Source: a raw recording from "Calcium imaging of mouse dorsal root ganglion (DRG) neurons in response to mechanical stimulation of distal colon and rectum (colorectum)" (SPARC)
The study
The authors record DRG neurons, ex vivo and still connected to the distal colon and rectum, while the gut is stimulated mechanically (distension, mucosal shear) and then chemically, to find which neurons respond and where they lie.

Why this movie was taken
It is one recording of many, covering several ganglia and mice, and was not chosen for what it shows. S1 ganglion, male mouse, 17.2 weeks, saline group. The file name gives the stimulus as mucosal shear (fluid flow along the colorectal lining); onset times are not recorded. VGLUT2 sensory neurons express GCaMP6f (brighter when calcium rises); only a small share serve the colon. Widefield. Top: fluorescence, reduced in size. Bottom: same field, aligned, each spot's rise over its baseline relative to its surroundings (black none, white 4%), lightly smoothed in space and time; it hides field-wide changes, and focus shifts, movement or debris can light it up. Rings or crescents there when tissue shifts are probably dust. 175 frames, one in 12 kept, about 35 s (timed from this mouse's other recordings); brief events can be missed. Scale unknown.

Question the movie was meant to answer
Do any neurons in this ganglion change their calcium signal during the recording, and if so which, when and for how long?

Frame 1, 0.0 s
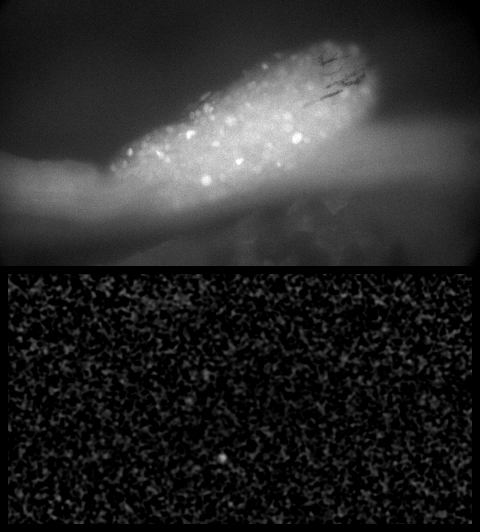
The S1 dorsal root ganglion is a swelling on the sensory root that houses the cell bodies of afferent neurons, each wrapped by satellite glia, with fibre tracts entering and leaving at either end. Each neuron has one axon that splits, one branch reaching a peripheral target and the other the spinal cord. In colorectal afferents, flow across the lining should deform the endings and open mechanosensitive channels; the resulting spikes can invade the soma, open voltage-gated calcium channels and brighten GCaMP6f. Since only a small share of S1 neurons serve the colon, shear should recruit few somata, probably scattered.

Most of the ganglion appears quiet now. Many round somata are visible, a few very bright, but these show almost no rise over baseline, so their brightness probably reflects high indicator expression or resting calcium rather than current firing. The exception is one compact, soma-sized spot near the ganglion's lower margin, beside but apparently not on a bright soma. It is already raised, so a dim neuron there may have elevated calcium, perhaps spontaneous or begun before recording. With stimulus onset unknown, shear cannot be credited, and a single frame cannot exclude a focus shift or debris.

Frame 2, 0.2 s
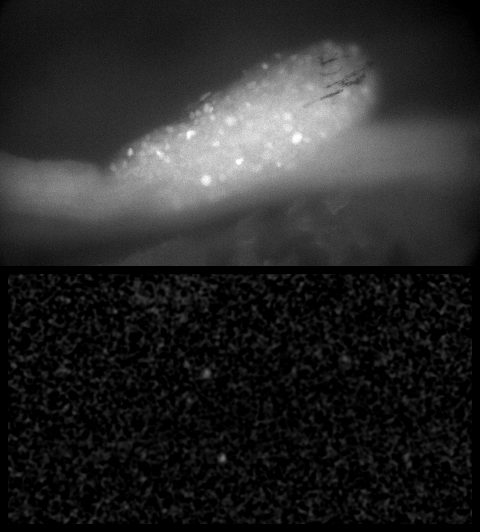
Most of the ganglion stays quiet, but the calcium signal may now involve a second cell. A soma-sized spot at the upper margin, in the cluster of fairly bright somata there, was barely above the noise and now stands out. A neuron there may have begun to fire, since GCaMP6f can brighten within a fraction of a second of spikes. The rise is very small, though, and the calmer background accounts for most of its new visibility, so this is provisional.

The neuron suspected near the lower margin is already losing its signal, by about a third in 0.2 s. It stays in the same place while it fades, as calcium leaving GCaMP6f in a fixed soma would, so a transient that began before the recording is probably decaying. Two frames, smoothed over time, cannot yet exclude a focus shift.

A fainter spot beside the dark streaks could come from slight movement of that material. If the two candidates are neurons, their wide separation suggests independent activity, not local spread between neighbours; shear remains unproven as the cause.

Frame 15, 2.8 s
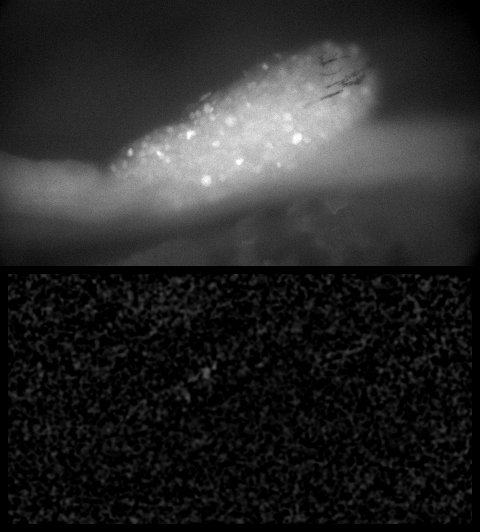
The ganglion recruits no clear new neuron in these 2.6 s, and the two candidates now diverge. The lower-margin spot, already weakening, is gone by 0.6 s and does not return. If it was a neuron, this fits the tail of a brief calcium transient that began before recording, with calcium being pumped out and buffered once firing stopped. Drifting debris or a focus change could also end it this abruptly.

The upper-margin spot, which coincides with a fairly bright soma, strengthens to about 0.6 s, then dims without vanishing. From 1.0 s it loses its compact, cell-like shape and stretches along the ganglion's edge, joined by faint streaks there. Calcium in one soma should stay within its outline, so slight tissue movement probably contributes to the later signal. This weakens my earlier suggestion of firing onset, though a small early transient remains possible. Neither candidate shows a clear shear response.

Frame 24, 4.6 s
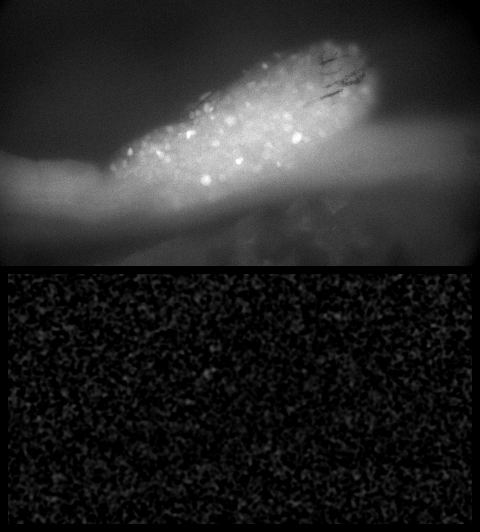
One neuron near the lower margin probably fires again. A compact, soma-sized rise, absent at 3.6 s, is distinct by 4.0 s, faint by 4.4 s and lost by 4.6 s. It lies beside the bright soma there, where the first candidate was, so my description of a signal that simply ended now looks incomplete. A fast rise and decay within about a second would suit one or a few spikes, which briefly open calcium channels before buffering and extrusion clear the calcium. Recurrence in one place, with little rise nearby, favours a dim neuron discharging intermittently over drifting debris or a focus shift, though it proves neither the cell nor a link to shear.

The upper-margin soma brightens modestly and becomes more compact at 3.2–3.6 s, then loses about a third of its rise but remains above background at 4.6 s. The streaks along the same edge fade at about 4.4–4.6 s, just as the ganglion makes a very small shift. Tissue movement therefore probably explains the streaks and may explain part of the soma's signal too; weak calcium activity is still possible. No other neuron clearly joins in.

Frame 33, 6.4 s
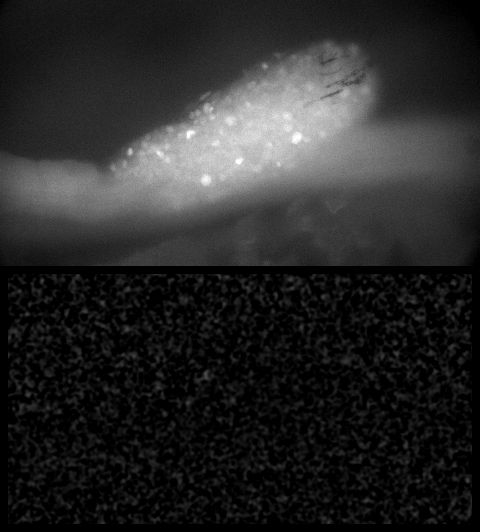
A second neuron near the lower margin, next to the first, probably discharges. A small, soma-sized rise appears at 5.0 s, peaks at 5.2 s and is gone by 5.6 s, about one soma's width from the site that rose at 0.0 and 4.0 s and closer to the bright soma. The first site stays at background meanwhile, so this looks like a separate soma that loads a little calcium from one or a few spikes and clears it within about half a second. It is weak, but it lasts several sampled frames while the tissue is nearly still, which favours calcium over movement. Such a pattern could be spontaneous, and nothing links it to shear.

The upper-margin soma stays above background, is most compact and brightest at 6.0 s, and weakens again by 6.4 s. With fewer streaks along the edge than before, weak fluctuating calcium in that neuron becomes somewhat more plausible, though a slight shift of a bright cell could still do this. The other neurons show no clear change, so any activity remains sparse, without the grouped onset that would suggest a shared stimulus.

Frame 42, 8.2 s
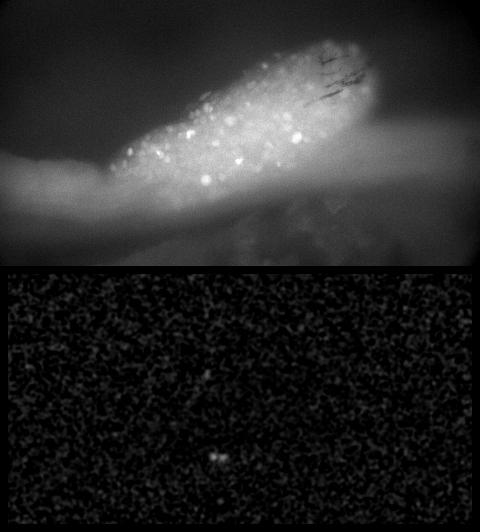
The two neighbouring lower-margin neurons now fire in turn and then together. The one nearer the bright soma rises at 6.6 s, peaks near 6.8 s and is gone by 7.4 s. The farther one rises from 7.4 s to a peak near 7.8 s, and at 8.0–8.2 s the nearer one rises again while its neighbour is still raised, so two distinct spots stand side by side.

Two separate spots at the same moment suit two somata, each loading calcium from its own spikes, and cannot be one drifting particle, although neither outline is clear in the raw fluorescence. The farther cell's rise is slightly stronger than its last, perhaps because more spikes are summing. In other work, DRG neurons that share no synapses have been described as exciting one another chemically (PMC4549732); that or a shared input could explain the overlap, but so could chance.

The upper-margin soma remains faintly raised, and no wider recruitment points to shear.

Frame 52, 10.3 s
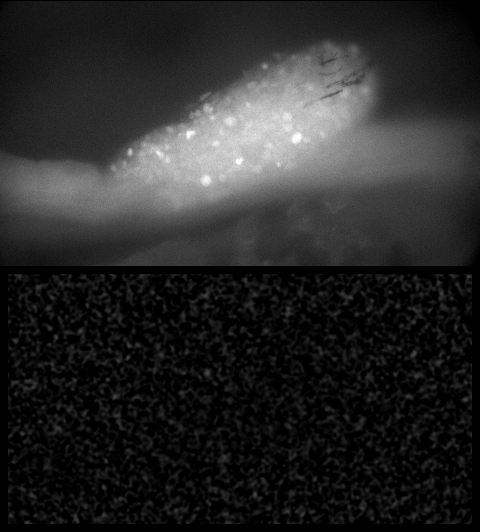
The lower-margin pair goes on firing, with the nearer neuron now dominant. The farther cell fades by 8.6–8.9 s; the nearer one dips only partly at 8.6 s, climbs again to its strongest rise so far at 9.1–9.3 s, then declines over about 0.8 s, still visible at 9.7 s and lost by 9.9–10.1 s. A new burst of spikes arriving before the calcium from the last had cleared would produce this stepped rise. The fast rise and slower decline fit calcium entry followed by buffering and extrusion; in other recordings, GCaMP6f in DRG somata returns to baseline within 1–2 s of spiking (PMC6513768).

A rhythmic movement, perhaps from perfusion, explains this poorly. Each site keeps its own irregular schedule (nearer, about 5.2, 6.8, 8.2 and 9.1 s; farther, 4.0 and 7.8 s), and the ganglion scarcely moves in this interval.

The upper-margin soma stays faintly raised, weakening after 9.3 s. No other neuron joins, so nothing indicates a shear response.

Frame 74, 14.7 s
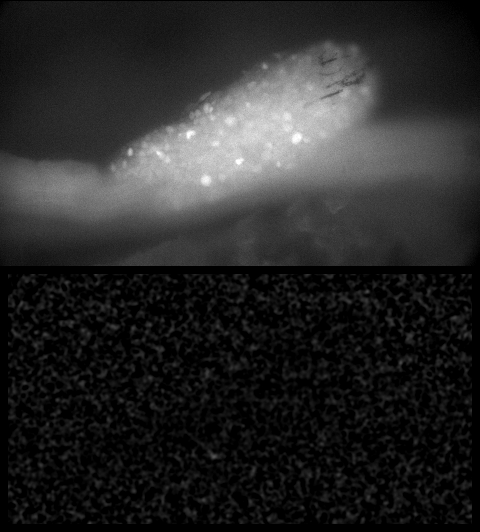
Both lower-margin neurons continue to fire intermittently, mostly at different times. The nearer one rises at 11.5 s, peaks at 11.7 s and declines over about 0.6 s, with a weak shoulder at its neighbour's place. The farther one alone then rises at 12.5 s and is gone by 13.1 s. After a quiet second the nearer one fires again, clear at 14.3 s, strongest at 14.5 s and already declining at 14.7 s. Each rise returns to its own fixed position, so two somata on separate schedules fit better than one object shifting by about a soma's width.

At 14.7 s a faint, thin streak runs from the nearer spot past the bright soma. It could be a neurite filling with calcium, a loose strand or chance noise; one frame cannot tell, and the compact transient before it does not depend on it.

The upper-margin soma is now barely above background, and no other neuron clearly joins, so shear recruitment remains unsupported.

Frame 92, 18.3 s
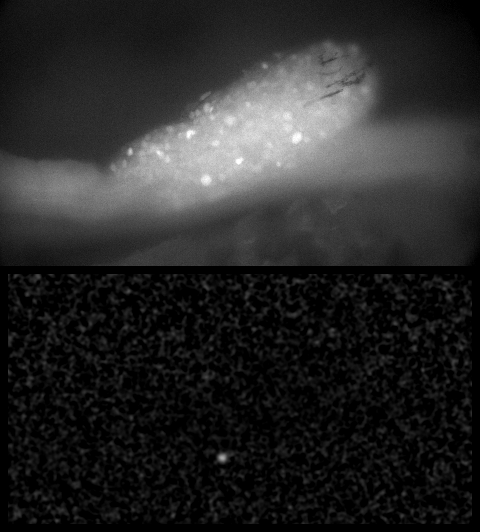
The farther lower-margin neuron moves into a longer discharge, while its neighbour fires once beside it. The farther site rises at 15.5 s and is clear at 15.7–16.1 s; at 16.3 s the nearer site joins, so both stand as separate spots, and the nearer one then fades from about 16.9 s. The farther site dips briefly, then climbs again at 17.1 s to a peak near 17.7 s and is still strong at 18.3 s. Spikes arriving faster than the soma clears its calcium would build up the signal this way; in other recordings, GCaMP6f transients in DRG somata begin to sum above about 0.5 spikes per second (PMC6513768).

Because both sites are raised at once, one small object moving between them cannot explain the sequence, although no distinct soma is visible there in the raw fluorescence. Brief dips between the sampled moments could also be missed.

The upper-margin soma stays barely above background and no other neuron clearly joins, so even a real discharge here would be isolated, with nothing tying it to shear.

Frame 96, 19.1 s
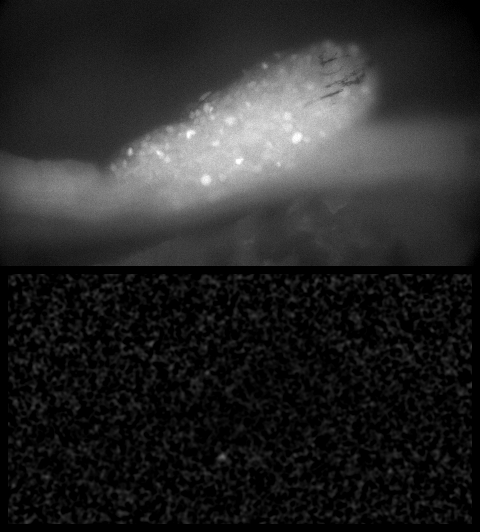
The farther lower-margin neuron is probably clearing calcium after its longer discharge. Its signal weakens from 18.3 s, pauses near 18.7–18.9 s and falls again, with about half still present at 19.1 s. If firing slowed, calcium buffering and extrusion, together with calcium leaving GCaMP6f, would produce this kind of decline, and a last spike or two could account for the pause. The signal fades in place while the nearer site stays silent and the tissue is nearly still, which favours a fixed soma over an object that moves.

Counting from 17.1 s, this episode has lasted about 2 s, the longest unbroken one so far at this site. The upper-margin soma shows only a barely raised point, and no other neuron joins, so there is still no sign of recruitment by shear.

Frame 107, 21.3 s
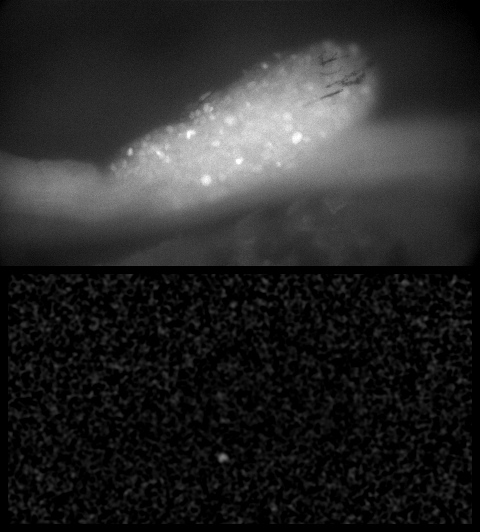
The farther lower-margin neuron discharges again after a short pause, with its strongest calcium rise so far. Its remaining signal is nearly lost by 19.3–19.5 s, then a compact rise returns at 19.7 s, builds for about a second to a peak at 20.5–20.7 s, and falls by about half within 0.4 s. It then levels off and is still clearly raised at 21.3 s. Calcium entry during a short train of spikes would produce the build-up; the plateau after a partial decay suggests that a few further spikes keep topping up the calcium while the soma buffers and extrudes it.

The signal stays in one place throughout, with nothing at the nearer site, and the ganglion scarcely moves, so a fixed dim soma explains it better than shifting tissue or debris.

The upper-margin soma is now indistinguishable from background, and no other neuron shows a sustained rise. Activity therefore remains isolated, and shear is not implicated.

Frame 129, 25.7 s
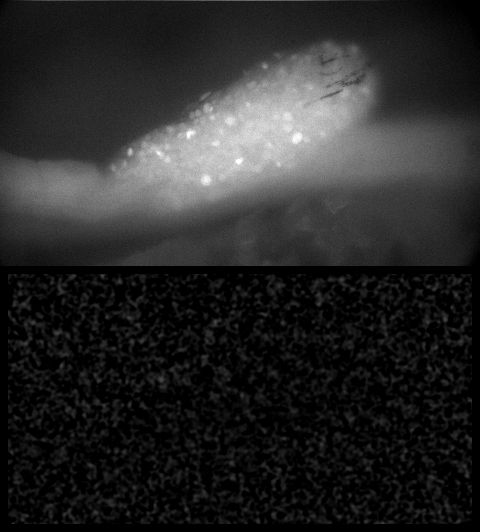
Another neuron, in the middle of the ganglion, fires twice. A compact, soma-sized rise there, barely above noise at 21.3 s, is strong by 21.5 s, peaks near 21.7 s and decays to a faint trace by 22.3–22.7 s. The same spot rises again within about 0.4 s at 23.5 s, peaks higher at 23.7 s, and decays gradually until about 24.9 s. Steep rises followed by decays of about a second are what spikes loading a soma with calcium, and the soma then clearing it, should produce. No distinct cell is evident at that spot, so it is probably a dim or deep soma.

The farther lower-margin neuron stays raised to about 22.3 s and is lost by 22.7 s, then fires again near 24.3 s and 25.1–25.3 s before falling silent by 25.7 s.

The two sites are raised together at 21.5–21.9 s, but their later peaks come at different times. That argues against one shared tissue movement and suggests independent firing. Two sparse, unsynchronised cells still do not demonstrate a shear response.

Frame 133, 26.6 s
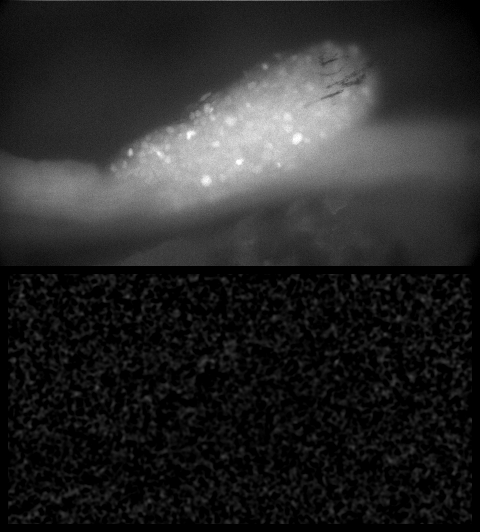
The ganglion is quiet throughout this 0.9 s: no neuron raises its calcium above the background flicker, including the suspected cells at the lower margin and in the middle of the ganglion. The slight unevenness along the upper margin at 26.6 s is no stronger than noise outside the tissue, so I do not count it as renewed activity in that soma.

The bright somata keep their fluorescence without a rise over baseline, which still fits high indicator expression or resting calcium rather than new firing. If the earlier signals came from neurons, those cells have probably cleared their calcium loads and are between discharges. The lower-margin site has paused this long before, so this silence does not show that its activity has ended. Single spikes may also load too little calcium to detect here. Nothing in this interval suggests a shear response.

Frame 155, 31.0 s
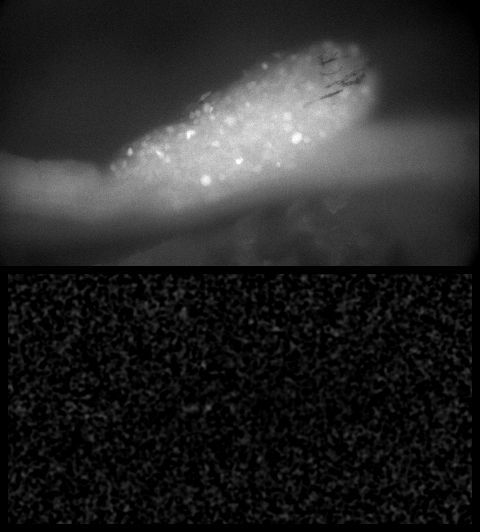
The lower-margin neurons have not stopped: they fire again, weakly and briefly. At 26.8–27.2 s both sites rise side by side, and the farther one shows a last faint rise near 27.6 s. After about two quiet seconds the nearer site alone rises at 30.2–30.4 s and fades by 30.8 s. Each rise is small and clears within about half a second, as one or a few spikes would produce in a soma that buffers and extrudes calcium quickly.

The pair near 27.0 s deserves some caution, because the ganglion shifts very slightly from 26.6 s and structures at the upper margin brighten with it. A displacement that small should change the lower sites by well under 1%, less than the roughly 2% rise at the nearer one, so calcium is likelier there; the farther site's smaller share is less secure. The rise at 30.2 s stands on firmer ground.

At 31.0 s a compact point appears in the middle of the ganglion, just above noise and about two soma widths from the cell that fired near 23.7 s. It may be another neuron starting to fire. Shear still recruits no identifiable group of neurons.

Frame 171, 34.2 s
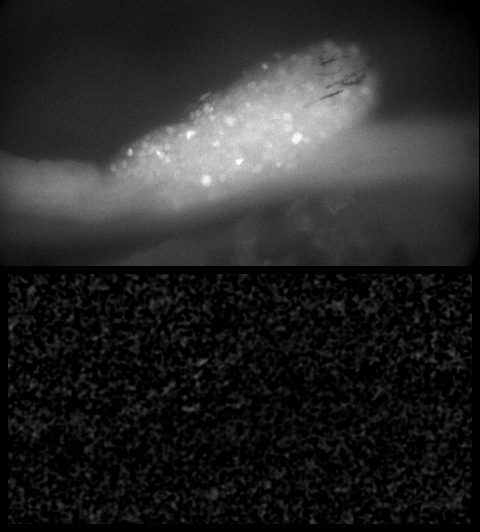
A fourth neuron, also in the middle of the ganglion, fires once. The compact point that appeared at 31.0 s peaks at 31.2 s and then decays smoothly, still visible at 31.8 s and lost in noise by about 32.2 s. A rise within about 0.4 s and a decay over about a second, from one soma-sized spot, is the calcium transient expected from one or a few spikes. No soma is resolved there, and the spot lies about two soma widths from the other mid-ganglion cell, so it is probably a separate dim neuron.

The other signals look mechanical. A faint sliver lingers along one edge of a bright mid-ganglion soma, and at 34.0–34.2 s thin streaks also appear at the upper margin, one on the elongated structure there. Calcium should fill a soma rather than trace its edge, so a slight tissue shift is likelier.

Both lower-margin neurons are silent throughout these three seconds. Near the end of the recording, the best evidence remains a few isolated, intermittent cells, without the grouped or sustained recruitment that would point to shear. With onset unknown, a sparse response cannot be excluded.

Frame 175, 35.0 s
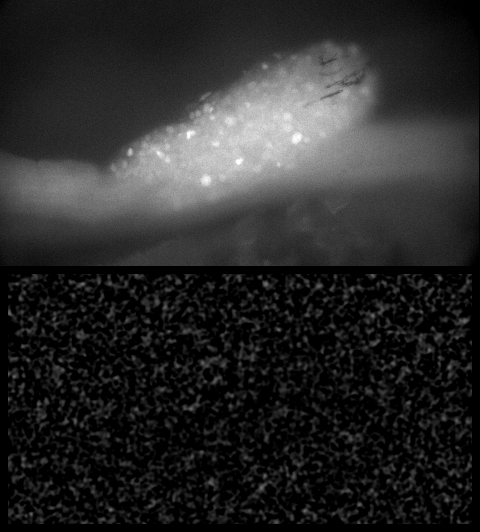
The nearer lower-margin neuron probably fires once more as the recording ends. A weak, compact rise appears at its usual place at 34.6 s, persists at 34.8 s and cannot be picked out at 35.0 s, when the background is noisier. It is as small as its rises near 27.0 and 30.3 s. The crescent along a bright mid-ganglion soma and the raised elongated structure at the upper margin show that the tissue has also moved slightly, so this last event is less certain than the others.

Over the whole movie, four dim somata probably changed their calcium: two neighbours at the lower margin, which fired intermittently from the start, and two in the middle of the ganglion, one firing near 21.7 and 23.7 s and the other near 31.2 s. Fast rises, slower decays and fixed soma-sized positions suit calcium transients, though none of these somata was resolved in the raw fluorescence. The upper-margin soma is weak evidence. Most neurons stayed quiet; with onset unknown, a response to shear is neither shown nor excluded.

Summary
The S1 ganglion houses sensory cell bodies whose axons link peripheral targets, including the colorectum, to the spinal cord. When spikes invade a soma, calcium enters through voltage-gated channels and GCaMP6f brightens; buffering and extrusion then restore rest. Here nearly all visible neurons stayed quiet, including the brightest somata, whose steady fluorescence probably reflects indicator level or resting calcium.

The activity came from a few dim sites. Two lay at the lower margin beside a bright soma, about a soma's width apart. The farther one was raised at 0.0 s and rose again near 4.0, 7.8 and 12.5 s, then in longer episodes at about 15.5–19.3 s and 19.7–22.5 s, and near 24.3 and 25.3 s. The nearer one rose near 5.2, 6.8, 8.2, 9.1, 11.7, 14.5 and 16.5 s, then more sparsely near 27.0, 30.3 and, less surely, 34.7 s. A mid-ganglion site fired near 21.7 and 23.7 s, and another close to it near 31.2 s. An upper-margin soma faded from weakly raised to background by about 21 s, probably in part through tissue movement.

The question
Yes: four neurons probably changed their calcium. Two at the lower margin did so intermittently, the farther one from 0.0 to about 25 s, perhaps 27.6 s, and the nearer one from 5 s to the end. Short rises lasted about 0.5–1 s; the farther cell's episodes lasted 2–4 s. Two mid-ganglion cells fired, one twice (21.5–22.3 and 23.5–24.7 s) and one once (31.0–32.0 s), each clearing over about a second. The clearest moments are 8.2 and 16.3 s, when both lower sites are raised as separate spots, 20.6 s, and 23.7 s. Peak rises reached about 4–6% in the raw fluorescence, far more than the tiny tissue shifts should cause there. No active soma was resolved in the resting image. Most neurons did not change. Without onset times, a shear response is neither shown nor excluded.

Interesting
1. The two lower-margin cells and the first mid-ganglion cell also fire in two other recordings of this ganglion, one under probable distension and one under shear. During the first, the nearer and mid-ganglion cells fire for several seconds, longer than they ever do here. They may be spontaneously active, or distension-sensitive. In a published survey using this kind of preparation, afferents answering both distension and shear were absent from S1 (PMC6513768), which makes a shear response less likely but does not exclude it. I am confident of cellular activity, not of its cause. Recordings with timed shear, and lidocaine on the nerve, which silenced spontaneous firing in other work (PMC11017743), would test it.

2. The two lower-margin neighbours rose mostly at different times but sometimes together, near 8.2, 16.3 and 27.0 s. This could be chance, a shared input or cross-excitation without synapses (PMC4549732). I am fairly confident of two cells, but not of coupling. Confocal imaging could separate them; stimulating one while blocking gap junctions or purinergic receptors would test coupling.

3. The brightest somata showed no clear rise. They may be healthy but unstimulated, high expressors, or damaged cells with raised calcium. I am confident of the lack of clear rises, not the explanation. High-potassium depolarisation, a calcium-independent reference marker and a viability dye would separate these.

